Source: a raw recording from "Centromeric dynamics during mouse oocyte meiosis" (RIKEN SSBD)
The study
The collection holds confocal time-lapses of mouse oocytes on SUMO, PIAS ligases, Sgo2 and PP2A at centromeres, and on centromeric cohesion. General background: PIAS proteins are SUMO ligases; Rec8 is a meiotic cohesin subunit cut by separase; CENP-C is a kinetochore protein.

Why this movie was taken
It is one of several recordings of oocytes expressing dominant-negative PIAS tethered to kinetochores through a Rec8 fragment, here non-cleavable ("nc") by its name; others use a cleavable one. The comparison presumably tests whether cutting the linker matters. Left: green, mNeonGreen on the fusion; magenta, H2B-mCherry (chromosomes); maximum projection of 10 planes 2.6 µm apart, so depth is lost. Right: transmitted light, middle plane only. Field 30 µm, 0.119 µm per pixel. 144 frames, about 5.6 min apart, 0 to 800.6 min; the stage at the first frame is not recorded. 21 frames are missing and black. Whole-field jumps are probably re-centring. Images are smoothed, gamma 0.8, with fixed contrast per channel; weak signal may be mostly background, and bleaching is uncorrected.

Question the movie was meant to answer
With this non-cleavable fusion expressed, where is the green signal over time, and how do the chromosomes behave during meiosis?

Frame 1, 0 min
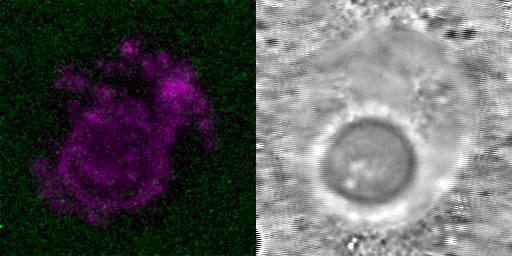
This is a fully grown mouse oocyte still in prophase I arrest, with its large nucleus, the germinal vesicle, intact. In transmitted light the germinal vesicle fills much of the field, bounded by granular cytoplasm, and holds one compact nucleolus about 10 µm across. H2B-mCherry marks chromatin wrapped around that nucleolus, with further clumps and strands reaching into the nucleoplasm. A perinucleolar rim like this usually goes with transcriptional silencing and readiness to mature, and no condensed bivalents are visible yet.

Normally, CDK1 activation breaks down the envelope, bivalents condense and a spindle aligns them. At anaphase I, separase cuts Rec8 along the arms so homologs part, while Sgo2–PP2A shields centromeric Rec8 until meiosis II. The experiment places a dominant-negative PIAS at kinetochores, probably through a CENP-C module, to disturb SUMO ligation there. If the Rec8 linker resists separase, that block should persist through anaphase I, when a cleavable version would be released.

The mNeonGreen signal is a weak cytoplasmic haze that drops to well under half its strength over the germinal vesicle, with no convincing centromeric foci. The fusion therefore appears to be held in the cytoplasm, shut out of the nucleus by the intact envelope, so it has not yet had access to kinetochores; some of the haze could be autofluorescence.

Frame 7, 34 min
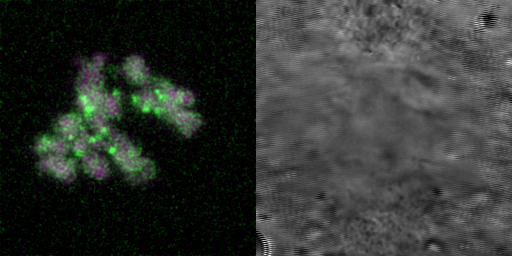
The oocyte has left prophase arrest: the germinal vesicle breaks down between 11 and 17 min, with the nuclear boundary and nucleolus both lost in transmitted light. The nucleolus was already smaller and flattened on one side at 11 min, so it was disassembling first, as expected when CDK1 activity rises. The chromatin then draws inward and, by 28 min, has condensed into thick bodies, probably bivalents, still in two loose groups and without a plate.

The fusion reaches the chromosomes in the same window. mNeonGreen foci are faint at 17 min and bright by 28 min, then smaller and more numerous at 34 min, perhaps as clustered centromeres separate. The foci fit kinetochore targeting, but a weaker coat over whole chromosomes shows that the fusion is not confined there. Envelope loss probably admitted a cytoplasmic pool, since the surrounding haze falls as chromosomes brighten; mitotic-kinase-enhanced CENP-C binding or ongoing translation could also contribute.

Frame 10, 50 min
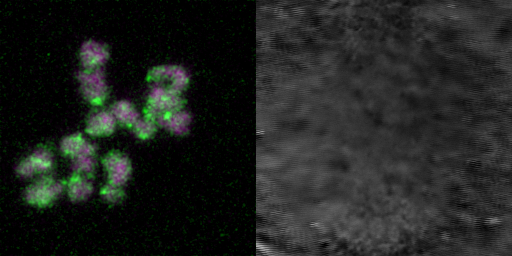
The oocyte is in early prometaphase I and its bivalents are individualising. The lumpy masses of 34 min have resolved by 45 min into rounded or elongated bodies with clear gaps between them, and the set spreads a few micrometres wider. About a dozen can be told apart, fewer than the 20 bivalents of a mouse oocyte, so some must still touch or overlap in projection. Condensin-driven compaction probably separates them; in other mouse oocytes a growing microtubule ball also pushes bivalents outward, but no spindle can be made out here. There is still no plate, only a loose chain linking the groups.

The fusion stays on the chromosomes but looks less centromeric. Bright foci are fewer, mostly at the ends or edges of bodies, where telocentric mouse centromeres would be expected, while the coat persists, patchy and often strongest along chromosome edges. The fusion may be binding along arms too, or its centromeric sites may be saturated; bleaching could also dim the foci.

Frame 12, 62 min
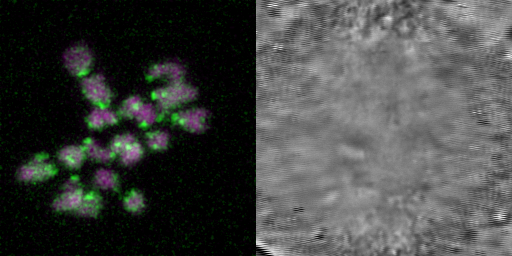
The bivalents continue to individualise through prometaphase I, and the fusion now marks their ends more clearly. About sixteen bodies can be separated, up from about a dozen, because touching masses have parted. They still form no plate, so they are not yet congressed. Condensation and perhaps early microtubule forces probably drive the spacing. A granule-poor zone surrounds the chromosomes in transmitted light, but no spindle is resolved in it.

mNeonGreen foci have become more discrete while the coat on many arms has thinned, leaving H2B-mCherry more exposed. Some narrow bodies carry foci at both ends, as expected if a bivalent's two homologous centromeres point apart; that alone does not show microtubule attachment. The loss of centromeric emphasis at 50 min was therefore temporary, and bleaching cannot explain this sharpening. The fusion may be shifting from arms to kinetochores, or compaction and rotation may simply be exposing centromeres. Residual coating shows targeting remains incomplete.

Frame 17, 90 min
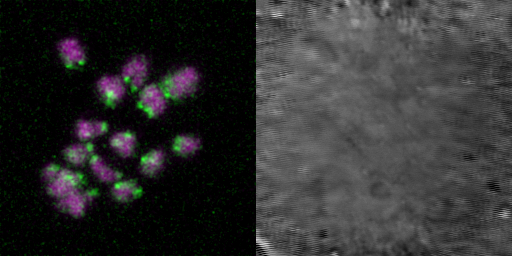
The bivalents remain in prometaphase I and spread apart, moving individually rather than gathering into a plate. The chain still present at 67 min has broken up by 78 min, and two central bodies touching at 78 min are clearly apart by 84 min. Others converge in projection near the lower edge of the group, so the count stays at about fifteen.

Many peripheral bivalents now carry their fusion foci on the side facing the group's interior, with arms outward; a few already did at 62 min. In other mouse oocytes, microtubules hold kinetochores inward and push arms outward around the early spindle. That probably applies here, though no spindle is resolved. One slender bivalent keeps foci at opposite ends, so orientation is mixed and attachment cannot be inferred.

The arm coat thins further while end foci persist, making the fusion more centromere-enriched. Selective arm loss is plausible; bleaching could also push the weaker coat below visibility.

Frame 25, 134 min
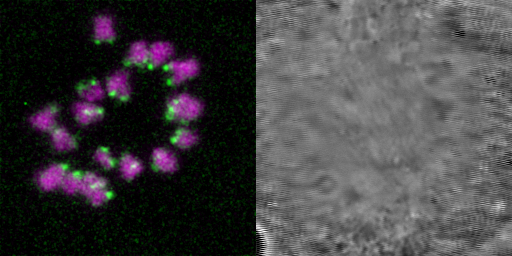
The bivalents have rearranged into an open ring, which resembles the prometaphase belt described in other mouse oocytes, where chromosomes gather around the surface of the young spindle before congressing to its middle. The bivalents first drew into two loose bands by 106 to 112 min, with a few still lying between them at 118 min, and by 129 min the centre had cleared. The ring persists at 134 min, with one bivalent still outside it and a row alongside its lower edge. A microtubule mass probably fills the cleared centre and pushes arms outward, but no spindle is resolved, and turning of the whole group could have brought an existing ring into view.

Many fusion foci sit on the ring's inner side, often as pairs on one bivalent, extending the inward-facing arrangement seen at 90 min. Some bivalents still point otherwise, so biorientation is not established. The arm coat is now faint, leaving the fusion mainly as small, probably centromeric foci. No homologs have separated, so linker cleavage remains untested.

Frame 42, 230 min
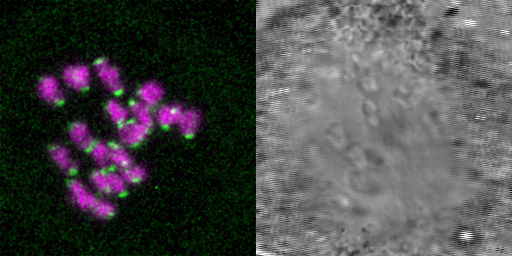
The bivalents leave the open ring and begin to share an orientation, which suggests that spindle poles are starting to pull homologous kinetochores apart. The ring is still open at 151 min and deforms by 168 to 179 min. By 196 min bivalents fill its centre, either by moving inward or because the belt has turned relative to the viewing axis.

By 213 min several bivalents have lengthened along a common oblique axis, and many keep it at 230 min. Some carry fusion foci at both ends, replacing the earlier inward-facing pairs. In other mouse oocytes, biorienting bivalents stretch like this, with cohesin resisting the pull. Biorientation is therefore plausible here, but it is incomplete: other bivalents are rounded or tilted, and no compact plate has formed.

At about 3.5 h after envelope breakdown, the missing plate is not clear evidence of a defect. The fusion remains mainly at bivalent ends. Homologs still appear joined, so linker cleavage remains untested.

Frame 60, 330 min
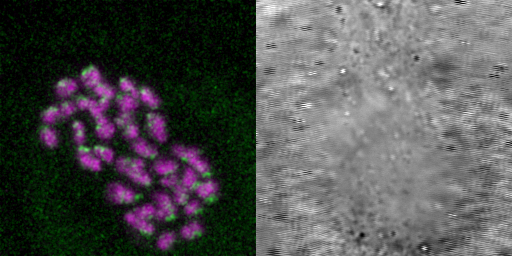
The homologs have separated: the oocyte enters anaphase I between 314 and 325 min. Until 314 min the bivalents packed closer and stretched along the shared oblique axis, many with fusion foci at both ends, but several outliers remained and no compact plate could be made out; if the spindle was tilted toward the viewer, projection would broaden a plate. At 325 min smaller, rounder bodies have replaced the elongated bivalents, and by 330 min about thirty lie in two groups drawn apart along that axis, with a few still between them. Many bodies lead with their fusion-marked ends, as expected if kinetochores are pulled poleward.

Arm cohesion has therefore been lost, presumably through separase cutting endogenous Rec8, so the non-cleavable fusion does not hold homologs together. Onset is about 5 h after envelope breakdown, against roughly 6 to 7.5 h in five sibling oocytes expressing this fusion or its cleavable form. Weakened checkpoint signalling or fragile cohesion could explain such early entry, but no oocyte without the fusion is available for comparison.

The fusion stays on the separated chromosomes, consistent with an uncut linker, although its foci are dimmer and patchier. Falling CDK1 activity, partial release or bleaching could contribute.

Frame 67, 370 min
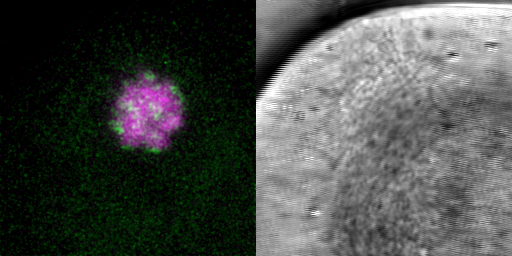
The oocyte completes the poleward movement of anaphase I within minutes, and one chromosome set then gathers into a telophase-like cluster. At 336 min about seventeen separate bodies form one rounded group, while the other set is already fading, probably leaving the imaged depth, which suggests that the spindle axis was tilted toward the viewer. A single laggard lies between them with its fusion focus toward the departing set, as if its kinetochore were being pulled that way, but its fate is not seen. From 342 min only one set remains in view. It shrinks from about 10 to 9 µm, and by 364 min its gaps have largely closed. Chromosome clustering after spindle forces fall probably explains this, although an end-on view could exaggerate it. The oocyte edge is nearby, but no polar body can be identified, so which set this is stays open.

Fusion foci persist inside and around the cluster, so the fusion survives segregation. By the construct's name mNeonGreen sits at the PIAS end, so cutting the Rec8 linker should free it from the kinetochore, and retained foci fit an uncut linker. They do not prove it: newly made fusion could rebind after separase is shut off, and siblings with the cleavable linker also keep some signal at this stage.

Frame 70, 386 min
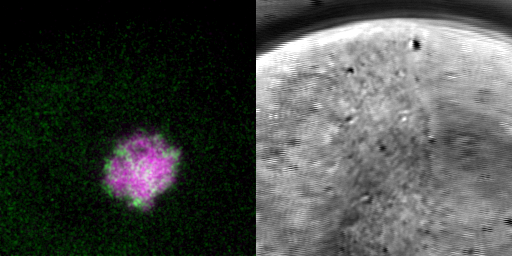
The chromosome set pauses as a compact cluster after anaphase I, neither dispersing nor forming a nucleus. It stays about 9 to 10 µm across, lobed and closely packed, so the earlier contraction has levelled off. In other mouse oocytes, CDK1 activity rises again and chromosomes stay condensed, passing to meiosis II without an interphase nucleus. That probably applies here, but no metaphase II spindle or aligned plate is resolved.

The fusion remains in discrete foci, many around the cluster's rim and some across its face, most distinctly at 375 and 381 min. Centromeres therefore still hold it about an hour after homologs separated. The blurrier interior foci at 386 min need not mean loss, since focus and rotation also vary.

The cluster's distance from the visible oocyte edge grows from about 12 to 17 µm. It may be moving inward, or the oocyte may be turning. No polar body or cleavage furrow is seen, so cytokinesis remains unconfirmed, although the relevant cortex could lie above or below this plane.

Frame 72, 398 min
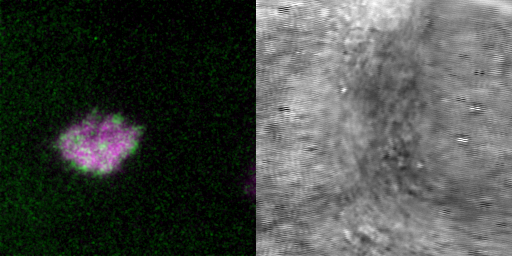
The two segregated chromosome sets are now well apart, and the one in full view changes from a rounded cluster into a flatter one. At 392 min a second H2B-mCherry mass carrying fusion foci appears beside it, and a faint trace of it remains at 398 min. It is probably the other anaphase I set, brought briefly into view by a field shift or oocyte rotation. The sets lie at least about 17 µm apart in projection, so segregation has not reversed. Which set enters a polar body is still unclear: smooth and granular cytoplasm differ in transmitted light, but no closed furrow is resolved.

The main cluster narrows from about 9 by 9.5 µm to about 10 by 7 µm. A new spindle could be starting to gather its chromosomes, but tilting of an already flattened cluster explains this equally well, and no metaphase II plate is established.

Fusion foci persist along the rim and within the cluster, and their presence on the second mass shows that both sets probably inherited the fusion.

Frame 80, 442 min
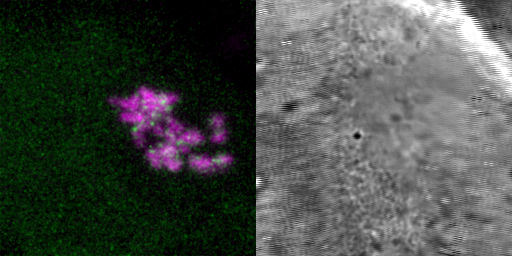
The chromosome set retained after anaphase I now opens out, probably as new microtubules push it into prometaphase II. It is still a compact cluster at 403 min, becomes a bent bar about 11 µm long by 414 min, and lengthens to nearly 14 µm by 425 min. By 442 min it spans about 15–16 µm, with gaps and at least two bodies detached. Rotation could explain the bar but not the gaps. The chromosomes stay condensed and no nucleus forms, yet no plate appears, so the 398 min idea of a spindle gathering them is weakened. Poor attachment or early sister separation could contribute, but chromatids cannot be counted.

Fusion foci are sharp at 403 min and dimmer by 442 min, while H2B-mCherry stays strong. The surrounding haze rises, so some fusion may have left kinetochores, although bleaching or depth could contribute. Broad granular cytoplasm suggests this is the oocyte's own set; a faint H2B trace near the oocyte edge could be the polar-body set.

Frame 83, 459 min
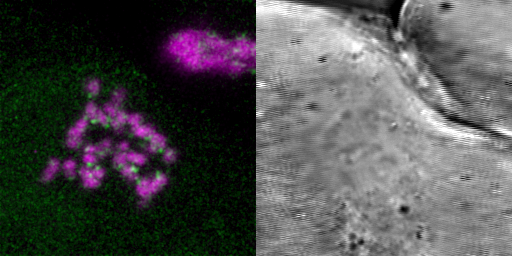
The oocyte has extruded a first polar body and keeps the dispersing chromosome set, which settles the question left open since 370 min. A separate rounded cell now lies against the oocyte, and the second H2B-mCherry mass, with a few fusion foci, falls within its outline. Its chromatin is a dense, poorly resolved body at least 10 µm long, while the oocyte's chromosomes individualise, so the two sets now behave differently.

The oocyte's set stays about 15–16 µm long but broadens from roughly 10 to 15 µm, and by 453 min it has parted into many small bodies. By 459 min these form an arch around a cleared area, with several foci facing inward. This resembles the prometaphase I ring, so a new microtubule mass is probably pushing them outward, though no spindle is resolved. Intact sister pairs and early-separated chromatids still cannot be told apart.

Discrete foci are again clear at 459 min, so the dimming at 442 min was probably not lasting loss of the fusion.

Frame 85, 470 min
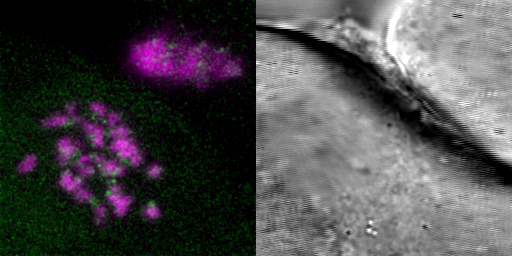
The oocyte's chromosomes stay dispersed in what is probably prometaphase II and move individually, still without congressing. The arch of 459 min does not persist: bodies occupy its centre by 465 min, and by 470 min they form an irregular field about 15 µm tall with three bodies set apart at the edges. This weakens the comparison with the prometaphase I ring. Unstable microtubule attachments probably let chromosomes wander, but rotation of the group could also fill the gap in projection.

About eighteen clumps can be separated at 470 min, but several are visibly compound, so this does not show that 20 sister pairs are intact. The fully isolated bodies are small: each carries roughly 2.5–4% of the oocyte set's H2B-mCherry, between the 2.5% expected of an average single chromatid and the 5% of an average pair. Early sister separation is therefore likely for some of them, although chromosomes differ in size.

Fusion foci remain, many in the group's interior, but are fainter than at 459 min; earlier dimming reversed, so this is not yet evidence of loss. The polar-body chromatin, now wholly in view, is an unresolved mass about 13 µm long, with weak foci.

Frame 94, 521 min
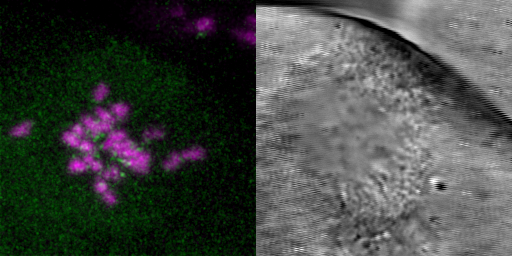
The oocyte's chromosomes draw partly together but still fail to align, so prometaphase II appears prolonged. By 487 min the scattered field has closed into a rounded group about 12 µm across, and by 521 min its core spans about 10 µm. Congression remains incomplete: one body stays well outside the group, about 7–8 µm from its centre at 487–493 min and 10 µm or more later, and new outliers lie on the opposite side by 521 min. A granule-poor zone roughly matching the core becomes distinct from 515 min. A spindle probably excludes organelles there, with outliers lacking stable attachments, though no fibres or poles are resolved and focus may sharpen the boundary.

Fusion foci remain between bodies in the core, many facing inward, so centromeric retention continues without evidence of biorientation.

The polar-body chromatin also loosens, from a tail at 481 min into branches of foci-bearing bodies by 493–504 min. The contrast drawn at 459 min was therefore temporary: its chromosomes also individualise, only later.

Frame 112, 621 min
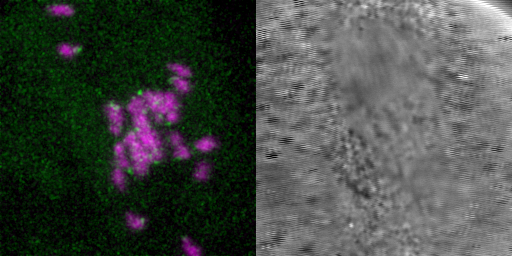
The oocyte still cannot align its chromosomes in what is probably prometaphase II, and some bodies move farther away while a core stays together. That core rearranges but remains roughly 10–12 µm across, so the gathering seen by 521 min does not mature into a plate. Outliers occupy opposite sides by 554 min, mostly toward two ends of one axis from 571 min, and the farthest lies about 17 µm from the core by 621 min, against about 10 µm earlier.

Anaphase II is unlikely, because most chromosomes remain central. Many outliers are probably single chromatids that have lost their sisters: each carries about 3.5% of the set's H2B-mCherry, and overlap within the core makes even that an overestimate, whereas a sister pair should average 5%. In other mouse eggs with weakened cohesion, sisters also split early and scatter (PMC9858517). A chromatid with one kinetochore cannot biorient, so microtubules would carry it toward or past one pole; badly attached pairs could do the same. The granule-poor zone lengthens and no longer matches the core, hinting at a reshaped spindle, though none is clearly outlined.

Fusion foci persist, some at the inner ends of outliers, almost five hours after homologs separated. Loss of the fusion therefore does not explain the misalignment, and its block on SUMO ligation could still be acting.

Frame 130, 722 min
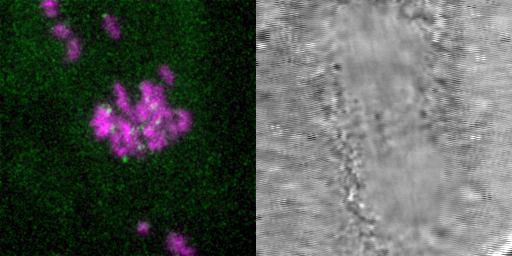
The oocyte's chromosomes now look as if they sit on a bipolar spindle, but alignment is only partial. The core, stretched along the spindle's likely axis at 621 min, loosens at 655 min and regathers by 689 min into an uneven band lying across that axis. At 722 min it is about 12 µm wide and 9 µm deep, too thick and ragged for a metaphase plate. The granule-poor zone extends over roughly 27 µm on both sides of it, with faint lengthwise striations, already visible at 655 min, that could be microtubules. The mismatch noted at 621 min is therefore better read as clear half-spindles flanking the chromosomes.

Chromosomes still stray toward both ends, more on one side by 705 min, and the farthest lie 15–17 µm out. Their H2B-mCherry content stays nearer that of single chromatids than of sister pairs, so most probably hold only one pole; mis-attached pairs remain possible. Most chromosomes stay central, so anaphase II has not begun.

Fusion foci persist, some now at outliers' outer ends at 689–705 min, as poleward pulling would predict, but their orientation is mixed.

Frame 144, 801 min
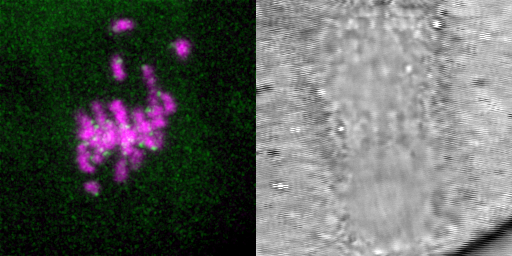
The oocyte ends the recording with a better-formed spindle but still incomplete chromosome alignment. The core becomes a clearer transverse band, about 11 µm wide and 6 µm deep at 789 min, then thickens to 8–9 µm by 801 min, so it does not settle into a tight plate. Chromosomes lie across the middle of the granule-poor zone, whose lengthwise striations strengthen the bipolar-spindle reading.

Along the less crowded half-spindle, the two outliers 14–15 µm out at 745 min are gone from there by 784 min; one body on that side is seen at about 12 µm at 778 min and 7 µm at 784 min, so at least one probably returned to the core. Several remain on the other side, up to about 12 µm out. Some carry fusion foci at their outer ends, suggesting poleward pull on kinetochores held by one pole, probably mostly in single chromatids.

Anaphase II has not begun, as expected in unfertilised oocytes arrested by cytostatic factor, but misalignment eight hours after homolog separation is unusual. The fusion persists in centromeric foci. Persistence alone does not predict the defect: of two sibling oocytes with this fusion, one also keeps outliers but the other aligns, while among three with the cleavable form two align and one scatters.

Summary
Meiosis halves the chromosome number in two divisions: arm cohesin is cut first, while protected centromeric cohesin normally keeps sister chromatids paired until meiosis II. This oocyte left prophase arrest when its germinal vesicle broke down at 11–17 min. Bivalents condensed by 28 min, individualised until about 90 min and formed an open ring at 129–151 min. They then stretched along a shared axis from 213 min, but no compact plate was seen. Homologs separated between 314 and 325 min, so arm cohesion had been released, presumably by separase. The retained set clustered without forming a nucleus, then dispersed from 403 to 442 min, and a polar body was recognised at 459 min. In meiosis II, chromosomes gathered partly by 521 min and strayed outward by 621 min; the isolated ones carry too little H2B-mCherry for average sister pairs, so many are probably single chromatids. From 689 min most formed a ragged band across a probable bipolar spindle. At 801 min alignment was still incomplete and anaphase II had not begun, as expected without fertilisation.

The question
The movie answers this partly. At 0 min the green signal was a cytoplasmic haze excluded from the germinal vesicle; it reached chromosomes at 17–28 min, after the envelope broke down, as foci plus an arm coat. By 62–134 min it lay mainly in foci at bivalent ends, probably centromeres (90 min frame). It persisted on both segregated sets, and in the oocyte through 386, 470 and 801 min, with foci at roughly half their meiosis I contrast. Chromosomes completed homolog separation, but remained misaligned in meiosis II, probably with early loss of sister cohesion. Because mNeonGreen sits at the PIAS end of the fusion, persistence fits an uncut linker. It is not proof: foci also remain, weakly in one oocyte, in three siblings with the cleavable linker, perhaps from newly made fusion. Those siblings do not divide cleanly by linker either. Two of three cleavable oocytes aligned in meiosis II and one scattered; of two other non-cleavable ones, one aligned and one kept a few outliers. Without oocytes lacking the fusion, and with so few, the defects cannot be firmly assigned to PIAS inhibition.

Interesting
1. Anaphase I began about 5 h after envelope breakdown, against about 6–7.5 h in five siblings, with no compact plate and outliers still present at 314 min. Weak checkpoint signalling or fragile cohesion could explain this. I am confident about the timing, less so about the missing plate, because the spindle was tilted toward the viewer, and about the cause. Mad2 and securin imaging, with controls and checkpoint inhibition, would test it.

2. Meiosis II chromosomes strayed up to 17 µm from the core and never settled into a plate. Isolated bodies carried about 3–4% of the set's H2B-mCherry, against 5–6% in two siblings that later aligned, which favours prematurely separated sisters over unstable attachment of intact pairs. Misalignment is clear; chromatid identity is likely but inferred from projections. Chromosome spreads, counts with a centromere marker, cold-stable microtubule staining and Rec8/Sgo2 staining would separate these causes.

3. Polar-body chromosomes opened into separate, foci-bearing bodies by 493–504 min, after the oocyte's set had dispersed. The polar body may follow a similar but delayed programme, or may simply have turned. I am moderately sure of the opening, less so of the delay. Deeper 3D imaging with tubulin and CDK1-activity reporters would test it.

